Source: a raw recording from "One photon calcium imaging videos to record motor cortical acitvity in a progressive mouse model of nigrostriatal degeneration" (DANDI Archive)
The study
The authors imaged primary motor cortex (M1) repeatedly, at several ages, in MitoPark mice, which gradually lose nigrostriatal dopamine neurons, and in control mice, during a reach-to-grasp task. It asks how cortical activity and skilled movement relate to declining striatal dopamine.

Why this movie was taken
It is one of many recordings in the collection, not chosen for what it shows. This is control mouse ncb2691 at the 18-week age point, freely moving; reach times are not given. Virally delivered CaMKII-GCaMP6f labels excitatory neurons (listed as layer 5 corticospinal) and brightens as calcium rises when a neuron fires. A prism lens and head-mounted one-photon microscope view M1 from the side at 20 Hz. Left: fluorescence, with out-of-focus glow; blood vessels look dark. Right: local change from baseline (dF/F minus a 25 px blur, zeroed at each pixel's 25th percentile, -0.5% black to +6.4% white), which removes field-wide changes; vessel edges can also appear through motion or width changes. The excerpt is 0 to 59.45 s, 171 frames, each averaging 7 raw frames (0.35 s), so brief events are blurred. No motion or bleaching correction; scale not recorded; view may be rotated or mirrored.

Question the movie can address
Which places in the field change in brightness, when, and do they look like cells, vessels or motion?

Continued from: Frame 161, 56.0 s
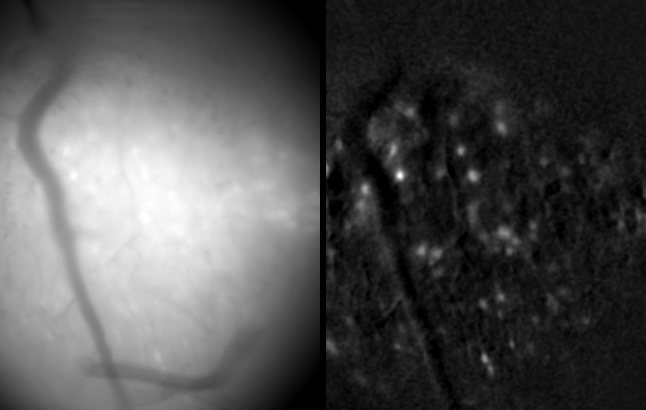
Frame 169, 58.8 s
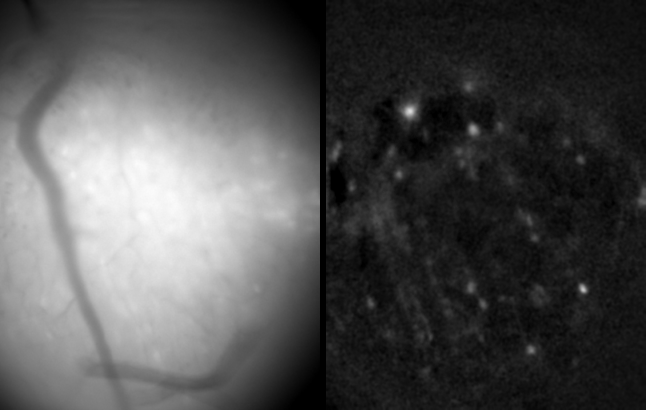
The broad activation collapses to a sparse set of excitatory neurons. As the tissue shift subsides at 56.3 s, compact spots in the central cluster and one between the two vessels are still bright, so they were probably real firing, while another between the vessels has halved; most are silent by 57.0 s. The neuron below the bend is still strong at 56.3 s, then fades gradually over the next two seconds, as expected if its spiking thins out rather than ending abruptly.

Other cells follow in turn. A central cell appears by 56.7 s, peaks at 57.0 s and fades over the next second. One lower-central cell peaks at 56.7 to 57.0 s, and its neighbour overtakes it by 58.4 s, another case of staggered firing side by side. A far lower cell rises from 57.7 s and peaks near 58.4 s, also in the raw fluorescence. The upper cell nearest the bend stays bright from 56.3 s, joined at 58.8 s by another across the upper tissue.

The vessel outlines brighten around 57.7 s, with another sideways shift and without matching gains in most of these cells, favouring motion or focus change for the lines.

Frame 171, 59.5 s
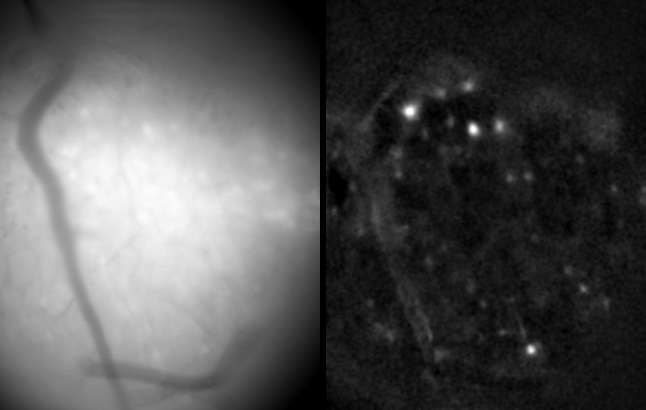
A local set of excitatory neurons in the upper tissue becomes active together as the excerpt ends. The cell nearest the bend, the one across from it and that cell's neighbour all brighten steadily from 58.8 to 59.5 s, the second also in raw fluorescence, and weaker spots appear above them. Only the cell nearest the bend belongs to the upper row seen around 47 s; the other members of that row stay dark, the neighbour was active from about 51 to 56 s, and the second was quiet until 58.4 s. This is therefore a new combination of cells rather than the earlier group returning, with shared input possible.

Meanwhile the central and lower-central cells fade by 59.1 s and the far lower cell declines. Below the upper set, one cell of a new pair peaks at 59.1 s, then falls level with its neighbour.

The lowest cell also strengthens, and a thin, branching line rises from it. A dendrite filling with calcium would fit, but the large vessel's borders sharpen too, so a vessel edge remains at least as likely. Opposite changes among fixed, compact spots still favour neuronal firing over motion for the cells.

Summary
Excitatory neurons in this control mouse's M1 take turns being active, so at any moment a sparse subset carries the raised calcium that GCaMP6f reports after firing: about 14 spots in a typical frame (4 to 30), out of roughly 150 sites that light up at some time. A diagonal row of central neurons, with a pair below it, was recruited in four episodes, peaking near 5.6 and 6.6, 9.1, 12.2 and 17.5 s, probably by shared input, then stayed silent as a group from about 20 s to the end. Other central cells brightened together twice, near 30.1 and 32.5 s. Beside the large vessel, activity lasted longer and returned to the same few cells: two that formed the bright pair at 0 s fired again separately, one from 20 to 26 s, the other from 33 to 40 s. After a lull near 44.8 s, a compact upper-tissue row became active around 47 s. One neuron below the vessel's bend, seen at 2 to 5 s and 48 to 50 s, rose abruptly at 53.2 s and stayed active for several seconds, within a broader activation that collapsed by 57.0 s. A few upper-tissue cells, a new combination, brightened together at the end. Corticospinal activity is patterned in time during precise reaching [PMC10175564], but this excerpt cannot link these groups to movements.

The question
The movie answers this partly. Compact, soma-sized spots throughout the tissue changed over fractions of a second to several seconds and look like neurons: they keep their places, change in opposite directions, recur, and often show in raw fluorescence (12.2, 33.6, 41.3 to 43.0, 53.2 s). Lines and bands along the vessels are mostly motion: the tissue shifts sideways by under a pixel from its mean position, and the difference between the two sides of the large vessel follows that shift closely (correlation about 0.9), as at 46.2 and 56.0 s. A second component is slower: from 18.9 to 21.3 s, and briefly near 33.2 s, the vessel and the field dimmed by a few percent, from blood volume or focus, which cannot be separated here. One exception is the arc at the bend, which rose about 17% near 38.5 s, far more than motion allows, and is probably out-of-focus active cells. Other diffuse patches, the loop at the bend and thin lines near cells remain uncertain, as does whether each spot is one cell.

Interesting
1. The same diagonal row was active in four episodes between 5 and 19 s, at uneven intervals, and not again. Its cells rise together far more than time-shifted traces would (mean correlation 0.86, against 0.43 at the 99.9th percentile), and this does not follow tissue motion. It could be an ensemble driven by common input, perhaps around one bout of movements. I am confident of the coactivity, but not of its cause. Aligning to video and looking for the row in the rest of the session would test this.

2. Neighbouring neurons often differed in timing: one lower cell outlasted its partner at 14.0 and 18.2 s, and two others traded dominance around 42.7 s, yet were strong together at 51.8 s. Different inputs, local inhibition or intrinsic firing could explain it. I am moderately confident, since blur may mix adjacent cells. Two-photon imaging with interneuron silencing could separate these.

3. Cells near the large vessel's bend sustained longer signals, with a median longest spell of 2.8 s against 1.4 s elsewhere, and the neuron bright from 53.2 s faded only gradually after 56.3 s. Long spells are not confined there: one far-edge cell built up from 29 s, peaked near 36 s and lasted until about 43 s. Repeated spiking is likely, but the local clustering could partly reflect overlapping cells and blur. Demixed event durations and simultaneous electrical recording could test it.

